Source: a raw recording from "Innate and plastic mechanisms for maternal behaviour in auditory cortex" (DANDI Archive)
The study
The authors image calcium in excitatory or inhibitory neurons of the auditory cortex of female mice while playing pure tones, pup distress calls, or calls morphed to be faster or slower. They ask how much of the cortex's sensitivity to pup calls is innate, and how experience with pups and oxytocin shape it. Virgin females are imaged before and during co-housing with a mother and litter.

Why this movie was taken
It is one of many recordings, collected to compare responses to calls with different intervals between syllables across animals and stages of experience. This is mouse NV32 (C57BL/6), a pup-naive virgin at baseline, before co-housing. The session label includes 61f, listed as a prototypical call; its other numbers are not explained. In vivo two-photon imaging of a calcium indicator (type not recorded) in excitatory neurons; a cell brightens as calcium rises with firing. One grey panel, fixed contrast, scale not recorded. The clip lasts 59.14 s (232 frames, about 0.26 s apart), taken from raw frames 1103-1336 of 2020. Running mean of 3 frames (0.8 s) and light smoothing; no correction for motion or bleaching. Tempo-morphed calls were played during the recording, but sound times are not stored, so brightening cannot be matched to a call.

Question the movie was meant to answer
Do excitatory neurons in a naive female's auditory cortex change calcium while tempo-morphed pup calls are played, and which cells, when and for how long?

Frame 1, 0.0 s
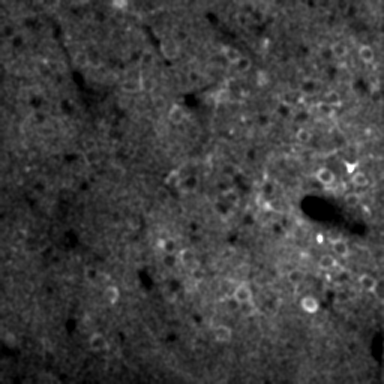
Excitatory neurons in the auditory cortex of a pup-naive female fill this plane, each carrying a calcium indicator. When such a neuron spikes, voltage-gated channels admit calcium, the indicator brightens within a fraction of a second, and pumps and exchangers then restore the baseline over about a second or more. Most visible cell bodies are rings, because the indicator sits in the cytoplasm and is largely kept out of the nucleus. Between them, the grainy neuropil pools dendrites and axons too fine to separate, with a few short processes standing out. Blood vessels carry no indicator and appear as dark streaks, the widest with several labelled neurons around it; the small dark round gaps are probably unlabelled or weakly expressing cells, including interneurons and glia, or small vessels in cross-section.

The recording asks whether these neurons respond to calls with altered syllable timing before any experience with pups, when responses would reflect innate or generally acquired tuning.

At this moment most somata are dim, consistent with the sparse firing typical of cortex. One ring below the large vessel, and two compact bodies beside it, are much brighter. A single frame cannot separate ongoing firing from high indicator expression or a filled, unhealthy cell; only change over time will.

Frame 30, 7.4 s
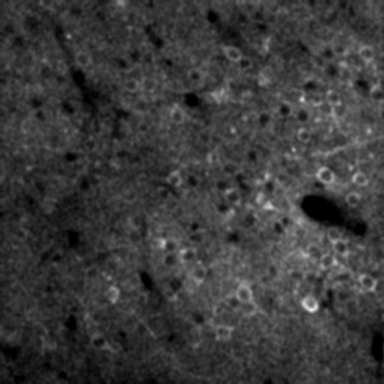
A few neurons fire strong, brief bursts while most of the population stays near its resting calcium. At 1.3 s a cell at the upper edge brightens and its branching dendrites light up together far from the soma, then are back in the background by 2.6 s, while the soma takes several seconds to decline. Calcium rising along a whole arbor at once suggests a spike burst propagating back into the dendrites, perhaps with local dendritic spikes.

The two compact bodies on either side of the large vessel dip slightly by about 0.5 s, take up more calcium to a second peak near 1.8 s, then shrink by 2.6 s and are gone by about 4.9 s. Two smaller spots nearby fall and rise with them more clearly. A signal that reloads and clears rules out filled, unhealthy cells; they are probably dendrites cut in cross-section, perhaps branches of one neuron. Neighbouring rings stay in place, so tissue movement is an unlikely cause. A small process near the upper left flashes at 4.9 s.

The bright ring below the vessel barely changes, favouring high expression or sustained calcium. Whether calls drove any of this is unknown.

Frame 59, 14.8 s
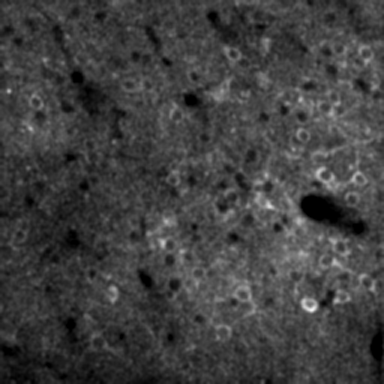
One excitatory neuron beside the steadily bright ring below the large vessel raises its calcium slowly and holds it. Its soma starts to climb at about 8.5 s, is a faint ring at 10.0 s, brightens through 11.3 s and peaks near 12.5-13 s; at 14.8 s it is still well above its starting level. A climb of some four seconds followed by a slow, uneven fall fits repeated spikes adding calcium faster than the cell clears it, rather than one burst. The ring next to it and the neighbouring somata hold steady, so a depth change alone is an unlikely cause.

A second neuron, near the left edge, becomes a distinct ring from about 14.3 s and is clear at 14.8 s, with small bright spots and brighter neuropil nearby, perhaps local dendrites or axons active with it. The two neurons are far apart and start seconds apart, so this looks like sparse, asynchronous firing rather than a population response.

The ring beside the first neuron still does not change, which further favours high expression. Some faint rings come and go with small focal shifts, so I do not count them as firing.

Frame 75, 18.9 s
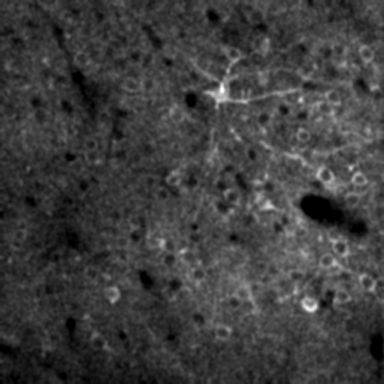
One excitatory neuron beside a small vessel in the upper part of the plane fires a strong burst, and calcium rises through its soma and much of its arbor together. It is only a dim patch through 18.2 s, then at 18.9 s the soma and several long dendrites stand out. Spikes propagating back from the soma probably open voltage-gated calcium channels along the branches, perhaps helped by dendritic spikes; the sampling is too slow to show where the rise began. Broken segments toward the large vessel light up at the same time, so they are probably its branches weaving through the plane. The soma is filled rather than a ring, perhaps because the plane misses its nucleus.

The left-edge neuron fades into the background by about 16.9 s, as calcium is cleared after its burst. Most other somata, including the steady ring below the vessel, barely change, so a large response in one cell does not mean broad recruitment of this population.

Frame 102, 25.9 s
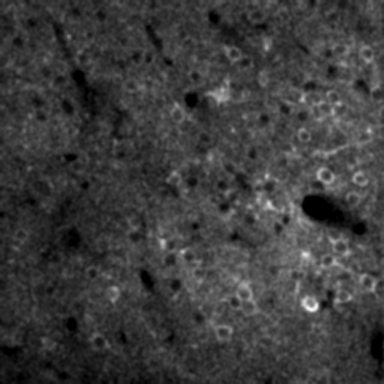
The excitatory neuron beside the small vessel clears its first burst, then fires again. Calcium leaves its long dendrites first: by 20.0 s they have mostly faded while the soma and a short proximal stretch stay bright, as expected of thin branches with much membrane for extrusion per volume. The soma dims by 21.2 s, rebounds at 22.3-22.5 s, then declines to a faint patch by 25.9 s. The second event does reach the distal arbor, but at only about a third of the first burst's dendritic rise. Fewer spikes, a lower spike rate or less dendritic spiking could each explain that; in visual cortex layer 5 neurons, small somatic calcium events likewise tend to fade along the dendrites while large ones spread (PMC6974354).

Two compact spots flanking the large vessel, apparently those seen at the start, flare together at 21.2-21.8 s and are gone by 23.6 s. Their repeated pairing supports dendrites of one neuron. The upper-edge neuron, active with them at 1.3 s, stays quiet this time in soma and branches, so it is probably not their owner.

A long process above the vessel persists through 25.9 s while the bursting neuron's branches vanish, so it probably belongs to another cell. Most somata, including the steady ring, show no clear change, so recruitment remains sparse.

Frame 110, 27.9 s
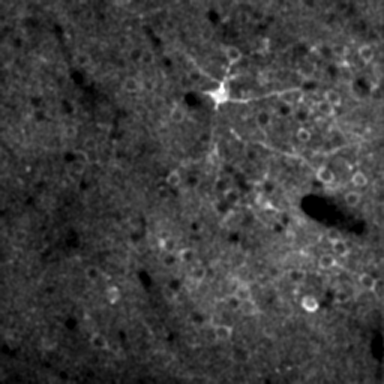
The excitatory neuron beside the small vessel fires a third time, and calcium again fills its soma and long dendrites together. The soma is still a faint patch at 27.6 s, then saturates at 27.9 s, a jump between neighbouring frames that fits a strong spike burst propagating back into the branches. Beads along its upper dendrite become faintly visible from 26.9 s, but focus also shifts then, so they are weak evidence that the dendrite led.

The broken segments running toward the large vessel light up in the same frame as the soma, as at 18.9 s, which strengthens their assignment to this neuron. The process above the vessel hardly changes, supporting a different owner. Strong arbor signal here and at 18.9 s, but only about a third as much at 22.5 s, suggests that dendritic calcium is graded with burst strength.

No comparable rise appears in other somata. One cell's bursts, about 9 s apart, could be call-driven or spontaneous.

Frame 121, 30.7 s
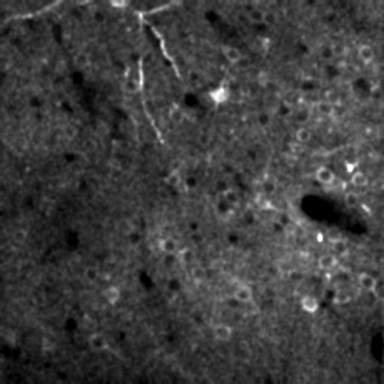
The excitatory neuron beside the small vessel stops firing strongly as other cells take over. Its burst peaks at 28.4 s, and calcium has largely left its long dendrites by 28.9 s while the soma stays bright. At 29.7 s the soma and main branches brighten again, more weakly, then fade through 30.7 s. This is probably a smaller burst, though a slight focus shift may exaggerate it, so the roughly 9 s spacing I noted was no rhythm.

A neuron at the upper edge, apparently the one active at 1.3 s, then fires. Its dendrites are faint at 30.2 s and bright along several branches at 30.7 s, as expected if a spike burst drives calcium entry throughout the arbor.

The compact spots flanking the large vessel flare at 30.7 s with smaller companions, strengthening the case for one neuron's dendrites. They were also bright with the upper-edge cell at 1.3 s. Shared input, a call or chance could explain that overlap; most somata remain quiet.

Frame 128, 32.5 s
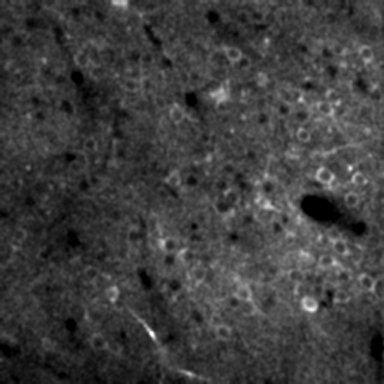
A third dendritic arbor takes up calcium just as the upper-edge neuron's clears, so activity passes between separate cells rather than rising across the population. The upper-edge branches stay bright through 31.2 s, drop sharply by 31.7 s and are almost gone by 32.5 s, the quick clearance expected of thin dendrites once spiking stops. The bright body at the frame edge, possibly its soma, is still visible.

The compact profiles flanking the large vessel fade over the same second, leaving a small remnant. They have now risen and fallen with the upper-edge cell twice, but also flared at 21.2 s without it. Input shared some of the time, or chance, fits that better than common ownership.

At lower left, two aligned process segments light up by 31.7 s and remain bright at 32.5 s. They are probably one dendrite dipping out of the plane between them. No soma brightens with them, so a back-propagating burst from an out-of-plane cell and a local dendritic spike both remain possible.

The neuron beside the small vessel keeps dimming without a new burst.

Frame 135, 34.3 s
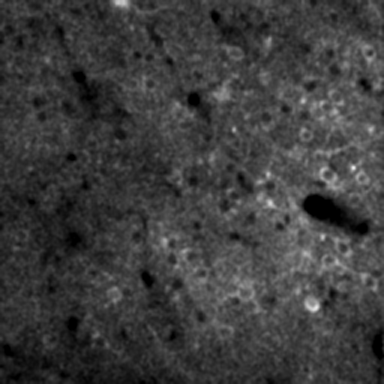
The dendrites flanking the large vessel and the upper-edge neuron's arbor take up calcium together again, about two seconds after their last shared event. The flanking profiles flare by 32.8 s and stay bright through 33.3 s. The one above the vessel shows short arms, as expected of a dendritic branch point, and small companion segments light up with it. The upper-edge branches strengthen by 33.0 s and peak near 33.3 s, but the 0.8 s averaging is too coarse to say which led. Both are much weaker by 33.8 s, and only remnants remain at 34.3 s.

This third pairing makes partly shared input more likely. It does not make all these branches one neuron, because the flanking dendrites flared at 21.2 s while the upper-edge cell was silent. Without call times, a sound response remains unproven.

The lower-left dendrite clears its calcium between 32.8 and 33.8 s with no soma joining in. The soma beside the small vessel keeps dimming. Many rings soften together by 34.3 s as focus shifts, so I do not read that as calcium loss.

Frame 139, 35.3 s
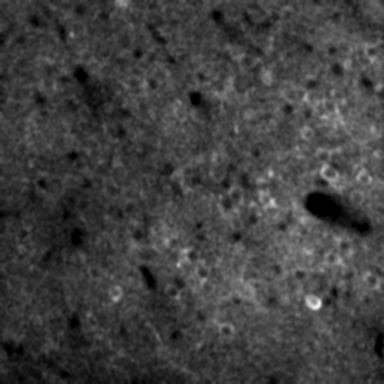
No excitatory neuron starts a clear burst in this second; recent calcium signals finish decaying while the tissue moves slightly through the focal plane. The soma beside the small vessel goes from a faint patch at 34.3 s to background by about 34.8 s and does not return by 35.3 s, which fits the end of its slow decline, with calcium extruded and no new spikes, though defocus probably hastened the last step. The last remnants of the dendrites flanking the large vessel are also gone by 34.8 s.

Rings below that vessel blur together and the long process above it breaks up, while one lower-left soma changes from a disc to a clear ring and a thin process near it sharpens. These opposite changes point to a different depth being imaged, not to coordinated silencing or firing. The upper-edge body dims too, but it is also sliding out of the field, so its calcium cannot be judged. The steady bright ring stays bright.

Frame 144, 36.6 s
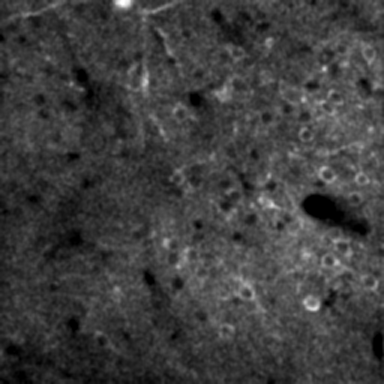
The upper-edge neuron probably fires again while the tissue settles back toward its earlier depth. Its body is dim through 35.8 s and saturated by 36.6 s, and its branches emerge faintly at 36.1 s, then stand out at 36.4 and 36.6 s. Body and arbor rising together fit another back-propagating spike burst. The returning plane also slides the body further into the field and exaggerates the rise, but these branches were nearly invisible between bursts at sharp focus, so movement alone is unlikely.

The dendrites flanking the large vessel do not flare this time, which weakens the idea that they and the upper-edge arbor belong to one neuron.

The many rings that sharpen by 36.6 s, as the lower-left soma loses its ring, reflect refocusing, not recruitment. The soma beside the small vessel reappears as a soft patch without its arbor, so its disappearance at 34.8 s was probably mostly defocus rather than completed calcium clearance.

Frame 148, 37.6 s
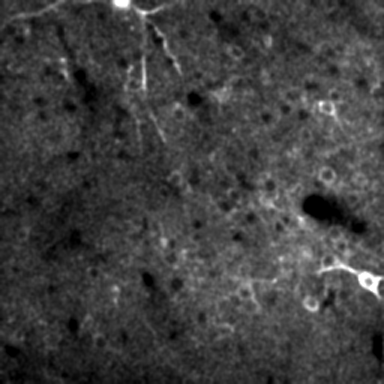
An excitatory neuron at the right edge, below the large vessel, abruptly fires what is probably a strong spike burst. It is a quiet ring through 37.4 s, then soma and dendrites are near saturation at 37.6 s, consistent with back-propagating spikes opening calcium channels along the branches. Its nucleus stays dark because the indicator is largely excluded from it. The leftward dendrite is faintly visible at 37.4 s, but the plane is shifting, so this does not show that the dendrite led.

A second neuron, in the upper right, brightens as a ring with a short process at 37.6 s. Shared input or chance could explain this near coincidence.

The upper-edge neuron's arbor strengthens and stays bright from 36.9 s while focus drifts, making real, probably repeated firing more convincing than movement alone. Other rings above the large vessel fade or disappear as depth changes, which I do not read as silencing. Three active cells are still few among the many visible somata.

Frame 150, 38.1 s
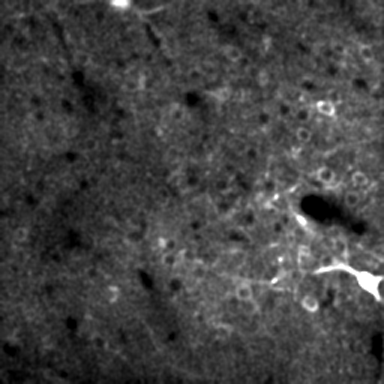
The right-edge neuron's calcium keeps climbing, and a spread of fine processes between it and the large vessel fills in the same frames. Its soma goes from a bright ring at 37.6 s to a saturated body by 37.9 s, with its leftward dendrite thicker and brighter, so the burst probably continues, although averaging also spreads a single jump over neighbouring frames. The dark nucleus disappears probably because light from the surrounding cytoplasm swamps it at this contrast, or because the plane shifted; indicator entering the nucleus need not be invoked.

A thick segment against the end of the large vessel, beads beyond it and a thin process extending past the leftward dendrite start by 37.6 s and are bright at 37.9 and 38.1 s. They rise with the right-edge dendrite and were quiet until now, so they are probably its branches weaving through the plane, though separate cells firing at the same moment cannot be excluded. They are not the compact dendrites flanking that vessel, which stay dark.

The upper-right soma stays bright, so at least two cells burst together here. The upper-edge arbor fades, partly because focus shifts. New faint rings near the vessel probably reflect refocusing.

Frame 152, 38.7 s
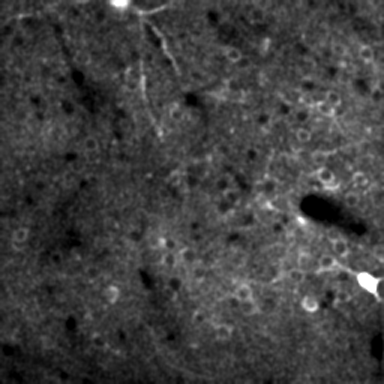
The right-edge neuron's dendrite loses calcium while its soma stays high, probably because thin branches have more membrane for extrusion per volume. The leftward dendrite is only a little weaker at 38.4 s and thin and dim by 38.7 s, whereas the cell body remains saturated, which could hide an early decline. The beads and thin processes that filled with it dim over the same frames, as expected if they are its branches. The thicker segment against the end of the large vessel lags and is still bright at 38.7 s, which fits slower clearance from a wider branch or a different owner. Rings beside the dendrite sharpen at the same time, so a returning focal plane may exaggerate its loss.

The upper-right soma drops to a weak ring within about half a second, a much briefer event than the right-edge cell's.

The upper-edge neuron's branches return from 38.4 s and lengthen by 38.7 s under a still-saturated body. Its arbor was probably still calcium-loaded at 38.1 s but out of focus; renewed firing remains possible. The compact dendrites flanking the large vessel stay dark throughout, so the upper-edge cell can be loaded without them.

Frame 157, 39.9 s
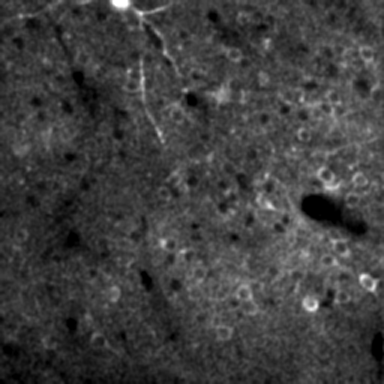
The right-edge neuron has stopped its strong firing and is clearing calcium, dendrite first and soma second. Its leftward dendrite fades to a trace by 39.4 s, while the soma falls from saturation at 38.7 s to a moderately bright ring at 39.9 s. Neighbouring rings and the steady bright cell hold their signal, so this is mostly real clearance rather than defocus. The dark nucleus re-emerges from 38.9 s as the cytoplasm dims, which supports glare at saturation, not indicator entry, as the reason it vanished. The thick segment against the vessel's end is largely clear by 39.4 s, between dendrite and soma in timing.

The upper-edge neuron behaves differently: its branches stay bright through 39.9 s. After earlier bursts they emptied within about a second, so repeated spiking probably keeps reloading them, although depth still varies slightly. The compact dendrites flanking the large vessel stay dark all this time, again arguing against a single owner.

Near the left edge, a branched patch brightens from about 38.5 s and a second body close to it from about 39.4 s, probably the start of firing there, with the slightly changed depth perhaps contributing.

The soma beside the small vessel looks slightly clearer, but without its long dendrites; a small depth change could explain that.

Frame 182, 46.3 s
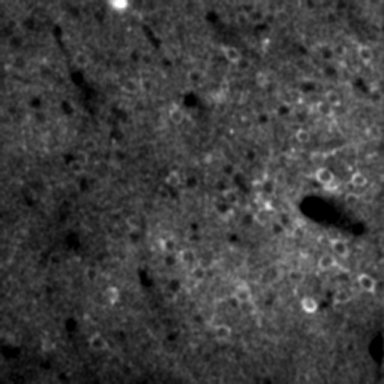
Near the left edge, a branching excitatory neuron or dendritic junction and a second body at the field edge take up calcium, clear it, and the branched one fires again. Both are diffuse patches at 41.0 s; the branched one has short arms at 42.0 s, and both peak together at 43.0 s. They fade by 43.8 s. The branched one then rebounds to its earlier peak at 44.8-45.3 s, with a process running down toward the edge, while the second body barely joins in, so they are probably separate cells that share some input. The branched one is background by 46.3 s. The imaged depth looks similar at 43.0 and 46.3 s, so this loss is probably mostly real clearance.

The dendrites flanking the large vessel flare at 44.3-44.8 s, and the upper-edge arbor peaks at about 45 s, in step with that second event. This looks like brief shared input to a few distant cells, although depth shifts at these moments could exaggerate the arbor and the branched patch.

The upper-edge arbor otherwise weakens, nearly vanishes at 43.0 s and disappears again by 46.3 s, while its soma stays saturated. Some of its dips accompany depth shifts, so I cannot count bursts.

The neuron beside the steady ring rises again, peaking near 42.8 s. The right-edge soma declines to rest. Most other somata stay quiet.

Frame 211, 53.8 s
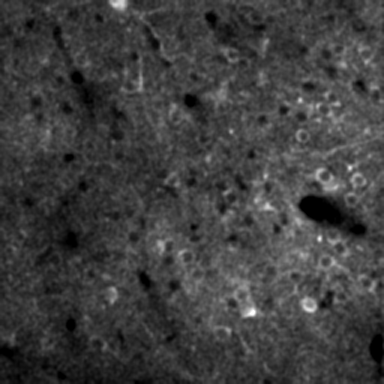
A previously quiet excitatory neuron between the steady ring and the lower-left somata fires a strong burst, clears most of its calcium, then fires again. It is near background at 47.6 s. By 48.9 s its soma and two short proximal dendrites are bright, the soma saturated, as expected of back-propagating spikes opening calcium channels. The dendrites empty by 50.2 s while the soma stays bright; the soma is faint at 51.2 s, rebounds at 52.5 s and fades again by 53.8 s. In the second burst the proximal dendrites rise about two-fifths as much as in the first, so that burst was probably smaller. The adjacent ring barely joins in, and some of its glow may be spillover.

The upper-right soma brightens briefly near 47.3 s. The upper-edge arbor brightens at about 48.1 s with the flanking dendrites dark, then returns at 53.8 s as those dendrites and the branched left-edge cell also rise. A common input reaching these cells at some moments but not others would fit; one owner for the flanking and upper-edge branches would not. Focus also varies here, so the arbor's size is uncertain.

Short process segments left of the small vessel flash at 52.5 s without an obvious soma and are gone by 53.8 s. Most somata remain quiet.

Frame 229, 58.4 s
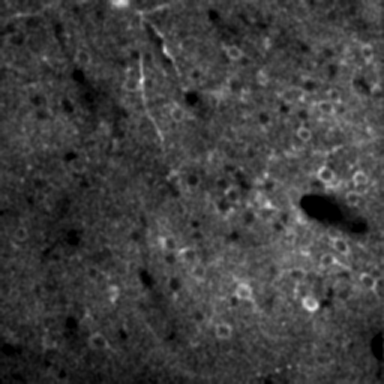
The twice-firing neuron between the steady ring and the lower-left somata finishes clearing its calcium, and the upper-edge neuron then probably fires again. The first soma is much dimmer by 54.5 s and near background by 56.1 s while the steady ring holds its signal, which fits extrusion without new spikes.

The upper-edge arbor is almost gone from 54.5 to 57.6 s, then at 58.4 s several long branches stand out together. A spike burst propagating back along them is the likeliest cause. Refocusing may add to it, since other rings sharpen too, including the one beside the first neuron, so I do not count that ring as firing.

The dendrites flanking the large vessel fade by 55.3 s and stay dark at 58.4 s. As at 36.6 s, that argues against a single owner, although depth could hide them. A row of small beads at the lower edge appears at 58.4 s, perhaps axonal varicosities.

This naive cortex thus shows sparse, mostly asynchronous bursts; whether calls drive them remains unknown.

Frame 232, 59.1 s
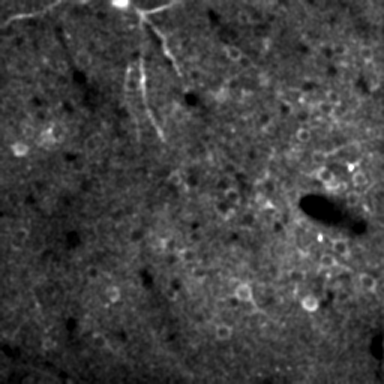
Two structures near the left edge take up calcium together, probably in a new burst, while the upper-edge neuron's arbor fills further. The lower soma is barely a ring at 58.6 s, clear at 58.9 s and brighter at 59.1 s, and the branched patch with a bright spot beside it rises in step. They sit where the pair peaked together at 43.0 s; the neuron that fired nearby at 14.8 s is a different one, closer to the upper vessels, and stays dark. A second joint rise favours shared local input, since the branched one also rebounded nearly alone at 45.3 s.

The upper-edge branches thicken, and a thinner parallel process emerges from 58.6 s. The dendrites flanking the large vessel flare by 58.9 s, about a second after the arbor began to rise. That delay, and their separate events earlier, favour different cells with partly shared input. Several other rings soften, so changing depth may contribute to the arbor and left-edge rises and to the apparent delay.

The steady ring still holds its signal, and most somata stay quiet. Across this minute, a few naive neurons burst repeatedly; without sound times, call responses cannot be shown.

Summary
Excitatory neurons signal here through sparse spike bursts. Spikes probably open voltage-gated channels in soma and dendrites, calcium binds the indicator, and extrusion then restores rest, sooner in thin dendrites than in the soma. Only a few cells showed this clearly. The neuron beside the small vessel filled its soma and long dendrites at 18.9 and 27.9 s, with weaker events at 22.5 and about 29.7 s. The right-edge neuron rose abruptly at 37.6 s, together with fine processes near the large vessel that are probably its branches, and was clearing by 39.9 s; an upper-right soma fired in the same moment. A neuron near the steady ring fired around 48.9 and 52.5 s, and one beside that ring rose slowly from 8.5 s and stayed raised for many seconds. The upper-edge neuron's arbor loaded repeatedly, including at 1.3, 30.7, 33.3, 36.6, 45 and 59.1 s. A left-edge soma fired at 14.8 s, and a different left-edge pair at 43.0 and 59.1 s. Most bursts started seconds apart while most somata stayed near rest. The tissue also moved through the focal plane, as at 35.3 s, so faint or simultaneous changes in many rings are not counted as activity.

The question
The movie answers it partly. Some excitatory neurons in this naive female do change calcium during a recording in which morphed calls were played. The clearest are the cell beside the small vessel (18.9 and 27.9 s), the right-edge cell (37.6-39.9 s) and the cell near the steady ring (48.9-53.8 s). The upper-edge cell is convincing at 1.3, 30.7, 39.9 and 59.1 s, although focus blurs its later timing. Somatic signals typically lasted a few seconds and dendritic ones often about one, lengthened slightly by the 0.8 s averaging. Without sound times, the movie cannot show that any call evoked these bursts, or that call tempo mattered. Quiet cells may have fired undetected spikes: in visual cortex imaged under population conditions, often fewer than a tenth of single spikes were detected (PMC8060029).

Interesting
1. The dendrites flanking the large vessel often flare with the upper-edge arbor (1.3, 30.7, 33.3, 44.8, 54, 59.1 s), but flare alone at 21.2 s and stay dark when it is bright at 36.6-39.9 and 48.1 s. In another recording of the same field, with pitch-shifted calls, the two were only loosely linked (correlation about 0.2). They are probably different cells that share some input. Brain movement or arousal at those moments could also contribute. I am fairly sure of separate owners, unsure of the cause. A volume tracing ownership, with sound and movement records, would test it.

2. Dendritic calcium is graded with burst strength. In the neuron beside the small vessel the distal arbor rose about a third as much at 22.5 s as at 18.9 s, and in the cell near the steady ring the proximal dendrites rose about two-fifths as much at 52.5 s as at 48.9 s. Spike number, spike rate or local excitability could set this; in visual cortex layer 5 neurons, small somatic events also tend to fade along the dendrite (PMC6974354). I am fairly sure of the grading, unsure of the mechanism. Faster imaging with patch recording would test it.

3. A left-edge soma and a branched neighbour rise together at 43.0 and 59.1 s, but at 45.3 s the branched one rebounds strongly and the soma little. That suggests two cells with shared local input rather than one arbor. My confidence is low, with few events and focus changes. Sparse labelling or single-cell photostimulation could separate these.

